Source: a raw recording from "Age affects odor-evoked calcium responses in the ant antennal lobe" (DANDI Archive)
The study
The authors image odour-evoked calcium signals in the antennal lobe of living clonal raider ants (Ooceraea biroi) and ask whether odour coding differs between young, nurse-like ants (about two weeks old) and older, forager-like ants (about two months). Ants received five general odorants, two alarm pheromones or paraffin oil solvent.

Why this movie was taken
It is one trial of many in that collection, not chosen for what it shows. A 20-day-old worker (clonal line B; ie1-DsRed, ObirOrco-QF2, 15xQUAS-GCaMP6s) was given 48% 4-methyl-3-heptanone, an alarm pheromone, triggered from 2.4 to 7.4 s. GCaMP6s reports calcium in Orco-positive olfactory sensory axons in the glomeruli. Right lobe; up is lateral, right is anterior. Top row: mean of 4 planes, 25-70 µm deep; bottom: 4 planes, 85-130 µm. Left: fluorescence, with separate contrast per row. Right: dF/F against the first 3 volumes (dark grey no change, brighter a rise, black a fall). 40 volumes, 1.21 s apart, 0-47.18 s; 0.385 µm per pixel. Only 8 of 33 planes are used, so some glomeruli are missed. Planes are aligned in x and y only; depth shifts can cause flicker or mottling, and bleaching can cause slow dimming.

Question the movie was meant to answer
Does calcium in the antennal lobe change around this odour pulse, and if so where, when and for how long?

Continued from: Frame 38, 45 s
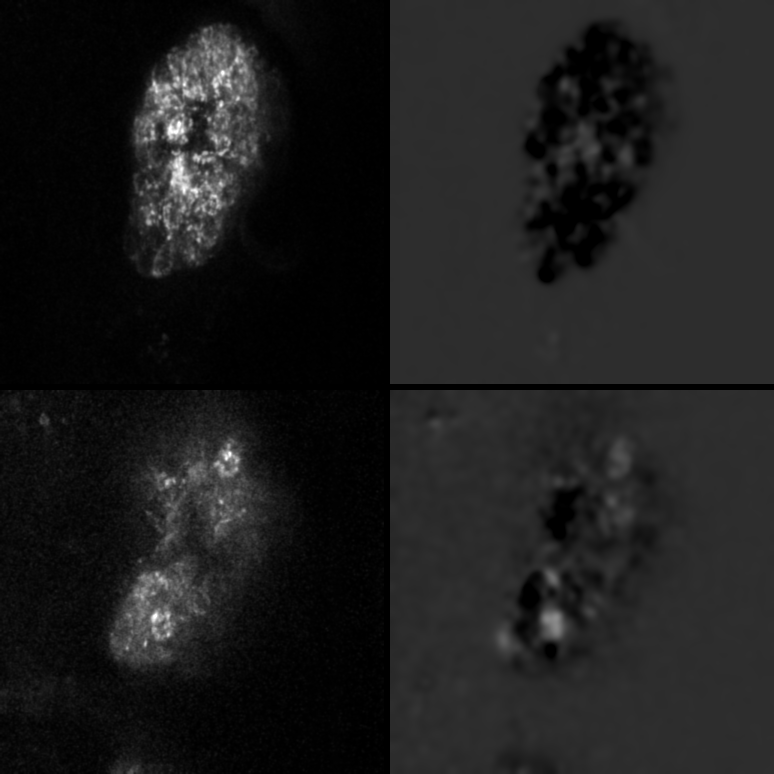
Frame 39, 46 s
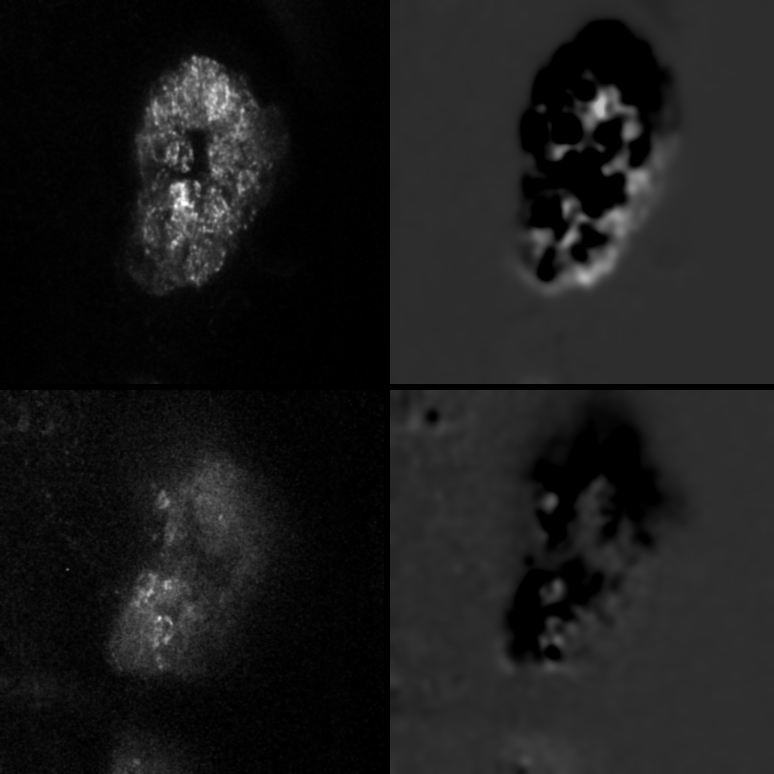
The brain has probably jolted again, more strongly than at 35 s, so this abrupt change is displacement rather than a late odour response. In the shallow lobe, the lateral edge retreats medially while the medial and anterior edges push outward. Terminals now occupy formerly empty space, producing a positive dF/F crescent there and a dark lateral cap. As in the first jolt, the unlabelled gap changes shape and the deep anterolateral glomerulus vanishes, but the shallow terminals around the gap are not the same section seen at 35 s, so the brain has moved further or in another direction. The main glomerulus moves much less sideways, so the brain probably tilted or shifted in depth as well. Repetition suggests body movement, such as muscle or gut contraction, though its source is unseen.

The main glomerulus keeps a recognisable but dimmer and broken terminal shell, and its compact dF/F patch breaks into weak fragments. Its calcium may still be raised almost 39 s after the alarm pheromone ended, but this sudden loss cannot establish recovery. Nor does the widespread darkening indicate inhibition, since the anatomy itself has changed.

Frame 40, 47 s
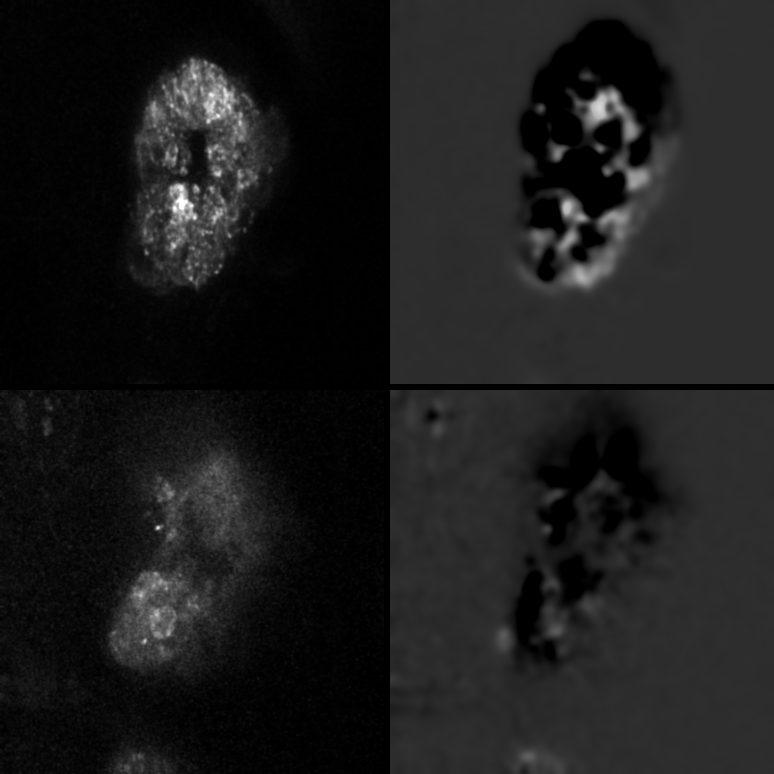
The brain is still displaced in the shallow lobe, but the deep lobe has moved partway back, into nearly the same position it held during the first jolt. In the shallow lobe, the altered unlabelled gap, dark lateral cap and medial-anterior dF/F crescent all persist. In the deep lobe, darkening across the posterior cluster breaks up and the posterior-edge patch reappears, as expected from tissue returning rather than new input. The anterolateral glomerulus remains missing, as it was at 35 s.

The main glomerulus's terminal shell closes again into a ring around a dark core, but only weak, patchy positive dF/F remains there. Because the deep anatomy now matches 35 s closely, the two moments can be compared: the glomerulus is dimmer than it was then, while its surroundings have hardly changed. Its axons have therefore probably lost more calcium in between, although they still stand out a little from the tissue around them almost 40 s after the alarm pheromone ended.

Overall, the alarm pheromone strongly recruited one main glomerulus by 4.8 s. Its calcium peaked at about 10 s, declined slowly and stayed above baseline until at least 45 s, so this trial shows most of its recovery but not the end.

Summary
Orco-positive olfactory neurons carry odour information from the antenna to glomeruli, where calcium entering their axon terminals brightens GCaMP6s. At rest (0 s), the right lobe shows baseline terminals and almost flat dF/F. The alarm pheromone (2.4-7.4 s) recruits a small set of axons: one deep medial-posterior glomerulus rises by 4.8 s as a terminal ring around a dark core. A weaker neighbour, distinct by about 8.5 s, fades from about 22 s. The main glomerulus peaks at about 10 s and then loses calcium slowly: its dF/F is about two-thirds of the peak at 18 s, about half at 24-27 s and about a fifth by 40-44 s. Lingering pheromone probably keeps driving its receptors ever more weakly, although slow calcium clearance could contribute. Shallow darkening spreads throughout, mostly from bleaching, as in ants given other odours, with depth drift making it patchy. The brain jolts at 35 s, largely returns by 38 s, then jolts again at 46 s; at 47 s the shallow lobe stays displaced, the deep lobe is partway back, and only patchy dF/F remains.

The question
Mostly answered. Calcium clearly rises during the pulse, in one deep medial-posterior glomerulus: it is absent at 3.6 s, clear at 4.8 s, strong at 6 s and highest at about 10 s. It then declines gradually and is still positive at 45 s, almost 38 s after the pulse. A weaker neighbour probably responds too (8.5-22 s). A shallow posterolateral patch and diffuse anterior deep brightening, both near +20% at about 10 s and fading afterwards, follow the same timing and are probable minor responses. The posterior-edge patch is uncertain, and patches appearing from 25 s are better explained by movement. Final recovery is unseen, because displacement at 46-47 s breaks the match to baseline, and bleaching and drift blur the exact rate. One trial without solvent, and only eight planes, cannot establish specificity or exclude missed glomeruli.

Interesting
1. The main glomerulus responds for far longer than the pulse. Its receptors may keep firing, or its terminals may clear calcium slowly. A lobe-wide isopropanol response in another ant also took tens of seconds to fade, so slow odour clearance may be general. I am confident of the slow decline, but unsure of its cause. Antennal recordings, an odour-concentration sensor, lower doses and clean-air flushing could separate these causes.

2. The main glomerulus brightens as a shell around a dark core (18 s), and a similar ring persists at 35 and 47 s. Receptor axons may end mainly in its outer layer, as in honeybees (PMC4148592), leaving the core to other neurites. I am fairly confident of the ring, less so of its cause. Full-depth imaging with synaptic and projection-neuron labels would test this.

3. The brain is abruptly displaced twice, at 35 and 46 s, though not into identical positions. Muscle or gut contractions could push it, perhaps through alarm arousal. Displacement is likely; a link to the pheromone is speculative. Four other recordings show no comparable jump, including two with the other alarm pheromone, 4-methyl-3-heptanol, so this may simply be one ant moving. Filming the body while comparing jolt rates across pheromone, solvent and no-odour trials would test it.

